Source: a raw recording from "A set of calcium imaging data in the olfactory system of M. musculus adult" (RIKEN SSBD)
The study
In vivo two-photon GCaMP imaging of the adult mouse olfactory system, from sensory neurons to mitral/tufted cells, comparing activity during nasal airflow and during odors at several dilutions.

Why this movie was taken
It is one trial of a concentration series in which butyric acid, 'Hex' (hexanoic acid or hexanal) and blank trials were recorded; it was not chosen for what it shows. The mouse is tracheotomized, with artificial sniffing at one cycle per 0.6 s (inferred). GCaMP3 (brighter when calcium rises) is in mitral/tufted cells, here probably dendrites in glomeruli (inferred). Odor: butyric acid 1:8100 (read from the file label). Both panels show the same 509 x 24 µm strip, 0.66 µm per pixel, enlarged 3x. Top: gray fluorescence, gamma 0.8, lightly smoothed. Bottom: dF/F against the 48-53 s mean, 4 µm blur: black no change, red +30%, yellow +80%, white +150% or more, blue -25%, cyan -50%. There are 207 frames, 0.106 s apart, each the mean of 3 scans, covering 48.0-69.8 s of a 73 s recording. Stimulus times were not recorded; onset near 55 s is inferred from other trials, and offset is unknown. No motion or bleaching correction; detector offset not subtracted.

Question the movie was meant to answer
Does calcium along the strip change during the trial with this odor dilution, and if so where, when and in which direction?

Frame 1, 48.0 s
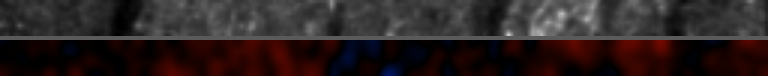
The strip probably cuts through a row of glomeruli in the olfactory bulb, where mitral and tufted cells spread their apical dendritic tufts to receive sensory axons. In mice, each glomerulus collects axons from sensory neurons sharing one odorant receptor. Odor makes those axons release glutamate, the tufts depolarize, and calcium enters through glutamate receptors and voltage-gated channels; GCaMP3 reports that rise, while local interneurons can inhibit the tufts and lower it. The experiment asks which tufts butyric acid at this dilution recruits or suppresses, on top of any drive from the artificial sniffs, since airflow alone can excite some sensory neurons.

At this moment, before the inferred odor onset, the tufts look to be at rest. GCaMP3 fills fine-textured neuropil patches tens of micrometers wide, about the scale of mouse glomeruli, divided by dark gaps that are probably vessels or unlabelled periglomerular tissue. One patch is brighter than its neighbors, which could mean more indicator, better focus or higher resting calcium. Calcium departs only weakly from baseline, slightly up in several patches and slightly down in a few spots. This could be sniff-driven or spontaneous activity, or just noise; one frame cannot distinguish them.

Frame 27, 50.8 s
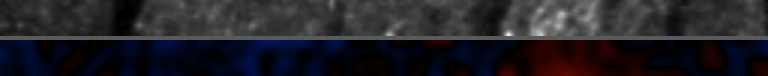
Before the inferred odor onset, the tufts already receive drive on every artificial sniff. Calcium in the brightest patch and the dimmer neuropil beside it swings about 10% above and below baseline every 0.6 s. It peaks near 48.5, 49.1, 49.7 and 50.3 s and is climbing toward the next peak at 50.8 s, with no lasting gain. The two parts swing in step and together span about 100 µm, so they may be one large glomerulus or neighbors sharing an input. In mice, airflow without odor is thought to drive sensory neurons in step with the sniff, partly by mechanosensation [PMC7378796], and that probably happens here.

Other tufts follow the same rhythm more weakly, by about 5% beyond the far gap and 2-4% elsewhere. They peak slightly later than the bright patch, by just under 0.1 s in part of the middle, which is why most are still below baseline at 50.8 s. Such local timing argues against a change in laser power across the strip. Sideways tissue movement at the sniff rate is under about 0.15 µm, though a focus shift is not excluded.

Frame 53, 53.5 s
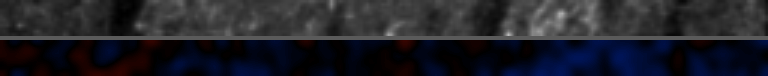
Still before the inferred odor onset, the tufts keep cycling with the sniff without gaining calcium. The bright patch rises once per sniff, near 50.9, 51.5, 52.1, 52.7 and 53.3 s, to about 7-11% above baseline. It dips about 8-12% below between rises and is falling into a dip at 53.5 s. So regular a beat rules out random noise and irregular bursting, and fits airflow-driven receptor input. Its size hardly changes, so that input neither builds nor tires.

The neuropil beyond the far gap cycles at the same rate with about half the amplitude and peaks about 0.05 s later. The near end and the middle swing by only 2-4%. Probably several glomeruli share the sniff drive with different strengths and timing. The blank trial shows the same rhythm, so it needs no odor. Breathing-related focus shifts could contribute, but they would have to differ from one patch to the next.

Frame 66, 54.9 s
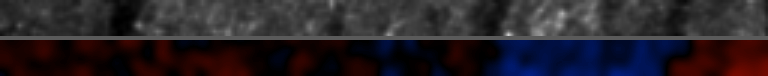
The tufts still show no lasting gain, and the bright patch and its neighbor complete two more sniff cycles. The bright patch peaks about 9% above baseline near 53.9 and 54.5 s and sinks about 10% below near 54.2 and 54.8 s. Each fall takes about 0.3 s. GCaMP3 can follow that, since at 37 °C the purified protein releases calcium at about 5 per second, a half-time near 0.13 s [PMC4630588]. Airflow-driven calcium entry and clearance can therefore account for the swing without requiring movement, although small focus changes remain untested.

At 54.9 s the pattern first breaks. Tufts beyond the far gap climb to 6-9% above baseline at a point in the sniff where one cycle earlier they were slightly below, and the near end edges up, while the bright patch stays low on its usual schedule. An odor response may be starting near the inferred onset, but one brief rise cannot decide.

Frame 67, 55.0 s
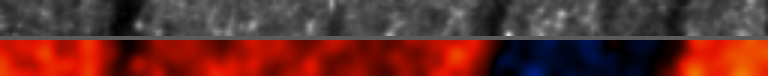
Tufts on both sides of the bright patch now take in calcium almost together, probably the first odor-driven volley from their sensory axons. Within about 0.1 s, GCaMP3 climbs to around 15-25% above baseline through most of the long middle stretch and to 30-40% at the near end and beyond the far gap, well above any earlier fluctuation. The timing matches the inferred onset, so the small climb beyond the far gap at 54.9 s was probably this response beginning. Such a fast, shared start suggests synchronous glutamate release as an inhalation delivers odor to several receptor types.

The bright patch and its dim neighbor do not join. They stay slightly below baseline even though their sniff rhythm should have them rising by now, so odor may already be interfering with their airflow drive. The response stops sharply at both flanking gaps, which favors separate glomerular input over a strip-wide light or focus change. Whether it lasts is still unknown.

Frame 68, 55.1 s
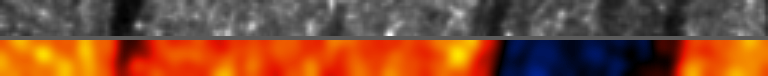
The odor response is still building: calcium roughly doubles its gain in 0.1 s in most responding tufts, to about 40% through most of the middle stretch, nearly 60% at the near end and 45-55% beyond the far gap. The same fine neuropil brightens in place, so calcium entry explains this better than a focus shift. GCaMP3 reports calcium with a delay, so the climb may still reflect glutamate released during one inhalation.

The middle stretch spans more than 200 µm, while adult mouse glomeruli have a median effective diameter near 78 µm [PMC12686850], so it probably holds several. The tufts beside the bright patch lead it, averaging about 60%; they may belong to a more sensitive glomerulus or contain denser dendrites.

Across the gap, the bright patch misses a sniff. It peaked at 53.9 and 54.5 s and was due again at about 55.05 s, but stays about 5% below baseline when it should be near +10%. In the blank trial the matching rise arrives on time. Odor has therefore already cancelled or retimed its airflow drive, through its receptors or through inhibition.

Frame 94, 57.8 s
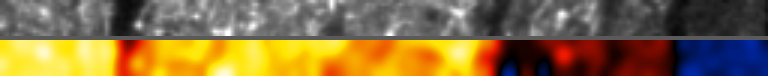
The odor response now splits into sustained and transient glomeruli. Tufts at the near end pass 100% above baseline by 55.4 s, hold near 130% from 55.8 to 57.0 s and are still about 105% at 57.8 s. The middle stretch also exceeds 110% by about 56 s, but its near half fades first, and its two halves now ripple out of step with the sniff, as separate glomeruli would. Their sensory axons are probably still releasing glutamate on each sniff.

Tufts beyond the far gap reach about 75% by 55.5 s, fall to 30% by 56.0 s, return to rest by 56.5 s and lie about 10% below baseline from 57 s. Their sniff rhythm vanishes too, so calcium entry has stalled. Local inhibition could do this, but lost sensory input is at least as likely: elsewhere, suppressed mitral/tufted calcium was nearly always matched by reduced glutamate release [PMC8059884].

The bright patch and its neighbor rise late, by about 20% at 55.4 s, then once per sniff to shrinking peaks. These come about 0.2 s earlier in the cycle than before odor, or equally 0.4 s later, so their drive is retimed and not simply weak.

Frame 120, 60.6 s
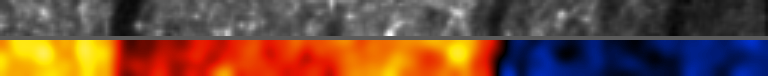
Odor drive weakens at different rates in the active glomeruli. Averaged over each sniff, the middle's near half falls from about 60% above baseline at 58.2 s to below 40% by 60.6 s, its far half from about 75% to 50%, and the near end from about 100% to 70%. Each carries a sniff ripple, so the gains of the near end and far half around 60.5 s are sniff peaks on a falling mean. Receptor adaptation, synaptic depression or growing inhibition probably trims each sniff's input.

The middle's near half now peaks in step with the bright patch and its neighbor, nearly half a cycle away from the far half and the near end. Before odor all of them peaked within about 0.1 s of one another. Odor has therefore retimed some glomeruli and not others, which a shared focus shift could not do; in other recordings mitral cells advance their sniff phase when excited by odor [PMC7378796]. The bright patch's dip at 60.6 s is one trough of this rhythm.

Tufts beyond the far gap stay 11-13% below baseline with almost no sniff ripple, under 1% against 5% before odor. Sensory input there is probably silenced or inhibited. The blank trial loses only about 1% there, so bleaching does not explain it.

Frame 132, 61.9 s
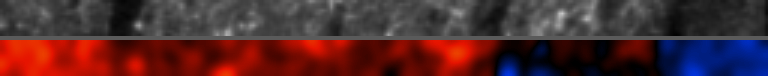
The active glomeruli now lose odor drive together, after a stretch of uneven decline. Sniff peaks that had been shrinking slowly collapse: the middle's far half drops from 54% above baseline at 61.0 s to 34% at 61.5 s, and the near end from 72% to 57%, while the near half still reaches 42%. By 61.9 s both halves are at about 15% and the near end is below 30%, all lower than any trough since odor arrived. The bright patch does not dim with them, which argues against a loss of laser light. Several receptor channels fading at once suggests that odor delivery has ended. In companion 'Hex' trials, strongly driven glomeruli also collapse between about 61.5 and 62 s, which supports this.

The bright patch and its neighbor rise near 60.8 and 61.4 s and sink between, following the sniff, and the middle's near half rises with them. The far half and the near end still peak slightly later, so sniff timing continues to differ between glomeruli.

Tufts beyond the far gap stay about 13% below baseline and show no clear sniff ripple, so their depression has not lifted with the fading excitation.

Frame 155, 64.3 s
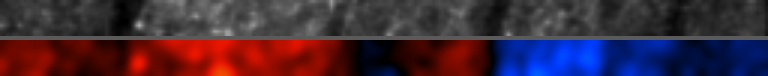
Odor drive drains away at the near end and in the middle's far half, while two other channels begin to recover. The near end's sniff peaks shrink from 39% above baseline at 62.1 s to 28% at 64.0 s, and the far half's from 23% to 15%, as expected if odor delivery has ended and odor is clearing. The middle's near half reverses: its peaks grow from 26% at 62.2 s to 35% at 64.1 s, so its sensory input is strengthening again. The low values at 64.3 s are a sniff trough.

Tufts beyond the far gap regain their sniff rhythm at 62.7 s, and successive peaks climb from about -9% to rest at 64.0 s. Whatever silenced them, inhibition or failing receptor input, starts to lift within about a second of the collapse elsewhere.

The bright patch sinks step by step: its sniff peaks fall from 8% above baseline at 62.0 s to 7% below at 63.9 s, and its trough reaches about -21% at 64.3 s, twice as deep as before odor. Its texture still matches baseline closely and the blank trial shows no such loss, so movement and bleaching explain it poorly. It keeps its ripple, so delayed inhibition or a loss of tonic input has lowered its calcium without stopping sniff drive.

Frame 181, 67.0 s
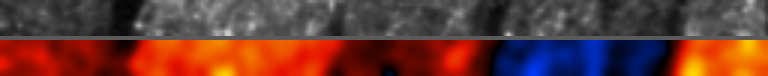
Tufts beyond the far gap pass from mild depression to strong sniff-timed excitation, the clearest new event since odor onset. Each sniff lifts them higher: average peaks reach 14% above baseline at 64.6 s, 23% at 65.2 s, 36% at 65.8 s, 46% at 66.4 s and about 52% at 67.0 s, and the troughs rise as well. So orderly a build-up suggests sensory input recovering sniff by sniff, more than a single post-inhibitory rebound. The blank trial shows nothing like it, so airflow alone is not enough. In the butyric acid 1:300 trial the same tufts respond briefly and then stay depressed to the end, so recovery may depend on lingering odor thinning enough for silenced receptor neurons to fire again; inhibition that slowly lifts is the alternative.

The middle's near half is re-excited too, with peaks of 40-44%, while the near end fades from 28% to about 20% and the far half stays near 15% or below. The bright patch keeps its ripple but remains below baseline, between about -8% and -22%. Such opposite trends exclude a light or focus change common to the strip.

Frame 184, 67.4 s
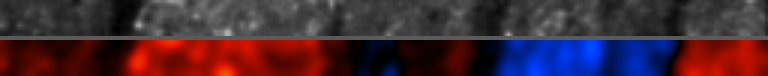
Calcium in the tufts beyond the far gap falls from about 52% above baseline to 21% in about 0.3 s, the downstroke of one sniff cycle. The trough is no lower than the one before it, near 18% at 66.8 s, so the late excitation is not failing; entry pauses between volleys while calcium clears. Measured from their earlier depressed level, the tufts lose about half their signal in that time, a pace GCaMP3 can follow.

Every other glomerulus falls too. The middle's near half slips from about 41% to 20%, its far half nearly reaches rest, the near end drops below 10%, and the bright patch returns to about -20%. The bright patch turns about 0.1 s before the far tufts, so these are sniff troughs with slightly different timing and not one shared dimming. During the odor, when the far tufts were depressed, their ripple shrank below 1% while the others kept theirs, so a strip-wide focus component is probably small. New inhibition of the bright patch is not needed.

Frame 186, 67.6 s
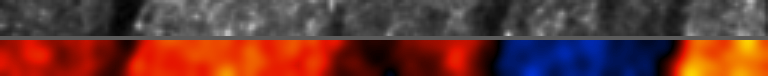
Calcium surges back into the tufts beyond the far gap, from about 21% above baseline to 31% at 67.5 s and 54% at 67.6 s, matching their 67.0 s peak. This is the next volley in a train that has recurred every 0.6 s since the tufts began to recover. Repeated glutamate release from their sensory axons explains it better than rebound firing alone, though lifted inhibition may be what lets each volley through.

The other glomeruli also recover: the middle's near half reaches nearly 40%, the near end about 22%, and the far half rises above rest, most clearly beside the gap next to the bright patch. The bright patch climbs from about -21% to -11% by 67.5 s and then stalls while the far tufts keep climbing. Its sniff peak simply comes about 0.1 s earlier, so it probably receives its airflow input sooner in the cycle; the far tufts' second step needs local calcium entry.

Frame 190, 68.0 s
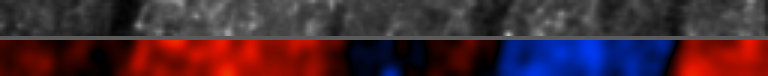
Sniff-timed drive to the tufts beyond the far gap completes another cycle. They peak near 56% above baseline at 67.7 s, then fall to about 22% by 68.0 s, 0.6 s after the 67.4 s trough and to the same level. Calcium is therefore not draining away from cycle to cycle, which strengthens the case for repeated sensory volleys.

The middle's near half follows, from about 43% to 21%, and its far half slips back to rest. The near end and the bright patch begin falling by 67.7 s, before the far tufts. The bright patch reaches about -22% at 67.9 s and is already easing at 68.0 s while the far tufts still drop. This order repeats the previous cycle, so it reads as glomerulus-specific sniff timing: the bright patch receives its input about 0.1 s before the far tufts. Calcium clearance between volleys can account for both falls, with at most a small contribution from focus changes. New inhibition of the bright patch is not required.

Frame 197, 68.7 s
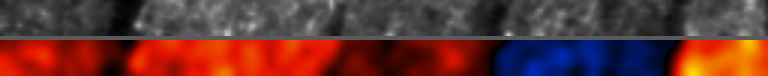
Sniff-timed drive to the tufts beyond the far gap passes through another cycle without weakening: calcium climbs from about 22% above baseline to 60% at 68.2 s, falls to about 25% by 68.6 s and is back above 50% at 68.7 s. Evenly spaced troughs about 0.6 s apart make repeated sensory volleys the best explanation, whether airflow or lingering odor triggers them. The middle's near half cycles with them, between about 21% and 40%.

The bright patch and the near end again lead, recovering by 68.1 s and easing while the far tufts still climb. The far tufts then step down evenly, through 54%, 42% and 28%, a fall that calcium clearance alone could produce. The bright patch swings only between about -10% and -22%, so its depression is neither lifting nor clearly deepening, yet it still receives sniff drive.

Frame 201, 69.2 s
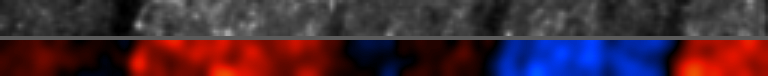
Sniff-timed drive to the tufts beyond the far gap delivers another volley. Their calcium peaks near 58% above baseline at 68.9 s, is still about 52% at 69.0 s, then falls to about 26% by 69.2 s, 0.6 s after the last trough. Peak and low match recent cycles, so repeated release from their sensory axons shows no fatigue.

The near end and bright patch already lose signal by 68.9 s while the far tufts and the middle's near half reach their peaks, so the glomeruli keep separate places in the sniff cycle. All then fall: the middle's near half from about 40% to 20%, the near end from 22% to 6%, the bright patch to about -20%. Calcium clearing everywhere between sniffs explains this, and the far tufts lose most because their volleys are largest.

The bright patch returns to its recent low and no further, so deeper inhibition is not needed. The near end, now barely above rest at its troughs, has lost most of its odor response.

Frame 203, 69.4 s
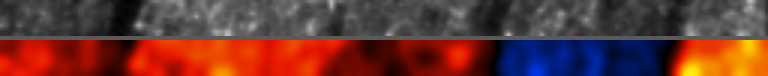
Sensory drive brings the tufts beyond the far gap another volley, still at full strength. Their calcium edges from about 26% above baseline at 69.2 s to 34% at 69.3 s, then jumps to about 55% at 69.4 s, with spots near 80%. It comes one sniff after the last rise, so repeated glutamate release on each sniff remains the best explanation.

The bright patch follows a different course: all its recovery, from about -20% to -10%, comes in the first step, and it then stalls while the far tufts surge. As in earlier cycles, its sniff phase is earlier, by roughly 0.1-0.2 s. It stays within its recent swing, so its depression has not lifted.

The middle's near half climbs to about 35% and the near end to about 22%. The far half rises above rest, most clearly beside the bright patch's gap, as at 67.6 s, suggesting that weak sniff drive persists there too.

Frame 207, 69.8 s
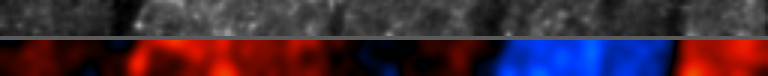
Sniff-timed drive to the tufts beyond the far gap continues to the end: calcium peaks near 61% above baseline at 69.5 s, then falls to about 24% by 69.8 s, 0.6 s after the last trough and to a similar level. The other regions fall with their own timing, the bright patch and near end first, as calcium clears between sniffs. The bright patch reaches about -24%, at most slightly below its usual low, so new inhibition is not clear.

The recording closes with odor recruitment mostly spent at the near end and in the middle's far half, which average 13% and below 10% over a sniff. The middle's near half still averages about 30%, dipping to 17% in the last trough. Calcium therefore changed differently in each glomerulus: sustained and fading, retimed and then depressed, or brief, silenced and then re-excited. The blank trial shows no such late excitation, so the far tufts' drive is an aftereffect of odor: lingering molecules, recovering receptor neurons or an off-response, each delivered on the sniff.

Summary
Mitral/tufted cell dendrites, probably within glomeruli, take up calcium when sensory axons release glutamate, while local interneurons can restrain them. From 48.0 to 54.8 s the tufts cycle around rest with every 0.6 s sniff, by about 10% in the bright patch and 2-5% elsewhere, probably from airflow. At 54.9-55.1 s calcium rises almost together through the near end, the long middle stretch and the tufts beyond the far gap, probably as inhaled odor reaches several receptor channels, while the bright patch misses its due sniff rise.

The channels then diverge. The near end plateaus near 130% above baseline until 57 s and declines; the middle, probably several glomeruli, declines in pieces, and all active channels collapse together near 61.5-62 s, the likely end of odor. The bright patch and the middle's near half shift their sniff phase during odor. The far tufts peak near 75% at 55.5 s, return to rest by 56.5 s, then stay about 12% below baseline with almost no sniff ripple. The ripple returns at 62.7 s and grows each sniff, cycling between about 25% and 60% by the end. The bright patch sinks from about 62.5 s and ends near -18% on average. The loss of ripple in one channel and the different phases in others show that the swings are mainly calcium, not tissue movement.

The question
Yes, calcium changes along the strip. It rises from 54.9-55.1 s at both ends and through the middle, far above earlier fluctuations (compare 48.0 and 55.0 s). The near end and middle stay raised for seconds; the far tufts fall below baseline from 56.7 s, then rise strongly from 64.6 s (64.3, 67.0, 69.4 s). The bright patch ends below baseline.

The blank trial keeps the sniff rhythm, but its sniff averages stay within about 10% of baseline, so the large increases and the late re-excitation depend on odor. Bleaching in the blank is at most a few percent, too little for the bright patch's fall. Limits remain: onset and offset are inferred from signal timing, this is a single trial at this dilution, and slow focus drift is not corrected. In the one butyric acid 1:300 trial checked, the far tufts do not recover, which hints at concentration dependence without proving it.

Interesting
1. The far tufts respond briefly, fall silent even to airflow for about 6 s, then re-excite in growing steps. Strongly driven receptor neurons can be silenced by depolarization, as shown in neurons lacking a cAMP buffer [PMC7198493], and could recover as odor clears; inhibition that lifts is the alternative. The sequence is clear, the mechanism uncertain. Image sensory-axon calcium and glutamate release here, block GABA receptors, and log odor concentration in the nose.

2. Odor moves the sniff phase of the bright patch and the middle's near half by about 0.2-0.3 s, while the near end and far half keep theirs. Timing could therefore signal odor where amplitude hardly changes, as in the bright patch. I am confident of the shift, less of its cause or whether it is an advance or a delay. Log airflow, repeat trials, and retime the sniffs.

3. The bright patch sinks after the other channels collapse, yet keeps its sniff ripple. Delayed lateral inhibition or lost tonic input could explain it; texture and the blank make drift and bleaching less likely, but my confidence is moderate. Repeat odor and blank trials with a calcium-insensitive marker, then silence short-axon cells.

